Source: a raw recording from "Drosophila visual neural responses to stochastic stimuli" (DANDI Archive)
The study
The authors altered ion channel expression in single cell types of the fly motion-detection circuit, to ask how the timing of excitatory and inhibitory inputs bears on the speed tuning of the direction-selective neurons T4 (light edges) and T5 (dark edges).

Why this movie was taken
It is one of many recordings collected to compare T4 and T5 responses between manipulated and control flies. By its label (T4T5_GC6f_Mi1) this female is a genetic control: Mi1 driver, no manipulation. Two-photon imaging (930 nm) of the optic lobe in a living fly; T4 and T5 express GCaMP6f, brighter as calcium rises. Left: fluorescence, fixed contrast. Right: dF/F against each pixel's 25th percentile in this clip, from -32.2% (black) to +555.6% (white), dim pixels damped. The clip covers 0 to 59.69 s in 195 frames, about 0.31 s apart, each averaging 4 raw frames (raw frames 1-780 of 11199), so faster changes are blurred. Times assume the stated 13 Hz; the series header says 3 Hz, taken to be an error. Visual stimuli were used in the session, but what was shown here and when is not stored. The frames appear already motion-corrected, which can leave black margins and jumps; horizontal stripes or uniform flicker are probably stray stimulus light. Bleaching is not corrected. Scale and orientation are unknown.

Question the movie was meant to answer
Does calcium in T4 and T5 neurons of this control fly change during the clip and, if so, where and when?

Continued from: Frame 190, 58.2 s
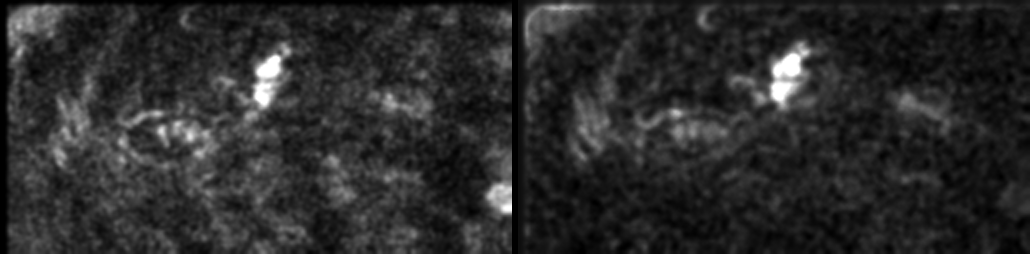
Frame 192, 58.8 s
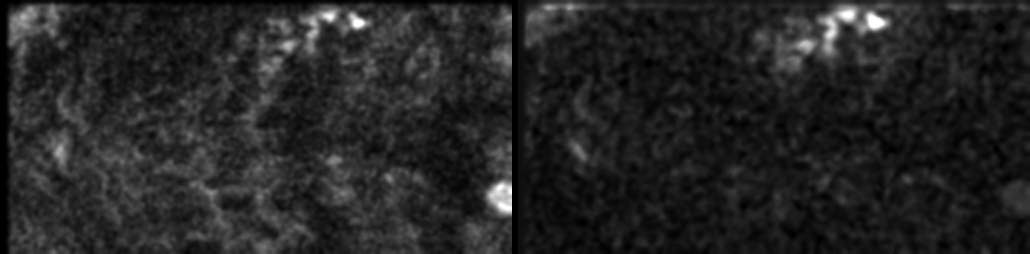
The calcium wave runs on through adjacent T4/T5 processes to the field border, as in the sweep near 10 s, while the processes behind it clear. Of the two intense swellings at 58.2 s, the one farther from the border is only weakly raised by 58.5 s, when the other has extended toward the border and a new spot has appeared beside it. By 58.8 s a winding process and two bright spots at the border lead, trailed by weak remnants. The rounded structure stays put, so this is probably a motion signal exciting successive columns, here moving outward rather than inward as in the bursts near 36 and 48 s. Whether it continues beyond the field cannot be seen.

The distant patch and the winding process by the original cluster are near baseline by 58.5 s, so excitation there has probably ended. Near the corner, the parallel neurites dwindle to one short segment, perhaps the last one driven or one that clears more slowly. The corner patch falls only slightly, so calcium there clears more slowly than in the wave or input continues; the thin raised line along the margin is a separate edge effect.

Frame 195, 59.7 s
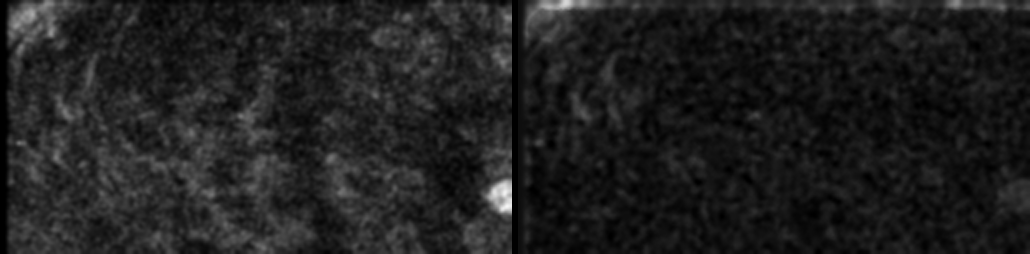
The border processes of the T4/T5 population clear their calcium within about a second, ending the last burst of the clip. The two spots that led at 58.8 s stay in nearly the same place but are dimmer by 59.1 s, leave a faint trace at 59.4 s and are gone by 59.7 s. No group farther inside takes over, so excitation has probably ended here or passed to columns beyond the field.

Near the corner, the short segment fades by 59.4 s while a few thin, curved neurites beside it become weakly raised. They may be neighbouring axons or neurites driven late; the tissue has not shifted measurably, though a small focal change could affect such fine processes. The corner patch is still raised at the end. It cleared over about two to three seconds after the 10 s sweep too, so this is probably slowly clearing calcium or lasting input there, and the bright line along the margin is separate from it.

Across the clip, calcium in this control fly did change, in brief, local bursts separated by quiet. Their stepwise spread, and the return of the first sweep's pattern 48 s later, fit motion crossing retinotopic columns in a repeated sequence, but identifying the stimulus needs its timing.

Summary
T4 and T5 neurons detect moving light and dark edges, respectively. From other work, they compare offset excitatory and inhibitory inputs, and preferred motion depolarises them and opens calcium channels, which GCaMP6f reports. In this control fly, a few processes were raised at the start, peaked at 0.3 s and were quiet by about 2.5 s. Calcium then rose in local bursts: an outward sweep to the field border (9.2 to 11.1 s), a slower rise in processes that the sweep had just crossed (11.7 to 16.0 s), a second outward wave with a lagging thin process (21.2 to 25.2 s), inward waves (34.2 to 37.8 s and 46.5 to 49.8 s), and a final outward sweep (57.2 to 59.4 s) that closely repeats the first. Within the waves, new processes filled as their neighbours cleared, while the tissue kept its place. This probably reflects motion exciting successive retinotopic columns. Between bursts the population was near rest, so effective excitation was probably absent. Most groups cleared within about a second, as channels closed and calcium was removed; a corner patch took two to three seconds.

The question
Yes, calcium in the labelled T4/T5 population changes, and the movie shows clearly where and when within this field. The strongest changes are confined to groups of processes at 9.2 to 10.8, 12.9 to 15.1, 21.5 to 23.1, 34.5 to 37.2, 48.0 to 48.9 and 57.5 to 59.1 s; 18.8 s shows rest, and 36.6 s has the widest activity. Sideways tissue movement is too small to produce these changes. The brief signal at 0 to 0.6 s is less secure in cause, because its onset was not recorded, and thin processes and the raised line along the margin need caution. The movie cannot separate T4 from T5, assign layers, identify the stimulus, or compare this fly with manipulated ones.

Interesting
First, five bursts begin about 11 to 13 s apart (near 9, 21, 34, 46 and 57 s), and the last retraces the first through the same processes 48.0 s later. This suggests a cycle of four stimulus epochs, about 12 s each. Two other control flies of the same genotype also repeat at their clips' ends the patterns they showed about 48 s earlier. Confidence is high for the repeat, moderate for the stimulus cycle and for absolute times, since the frame rate is assumed. Aligning the full recording to stimulus timing would test this.

Second, waves run outward near 10, 22 and 58 s but inward near 36 and 48 s, and they cross much the same region. Opposite motion directions may drive intermingled processes or adjoining layers. Confidence is high for the reversal, low for its cause. Edges in known directions with layer markers or separate T4 and T5 drivers would test it.

Third, a thin, straight process near one corner lags the main cluster at 22.8 to 25.2 s but precedes it at 46.5 to 47.1 s. It could serve different retinotopic columns. Confidence is low, because two events are few and focus may shift. Receptive-field mapping with volumetric imaging would test it.

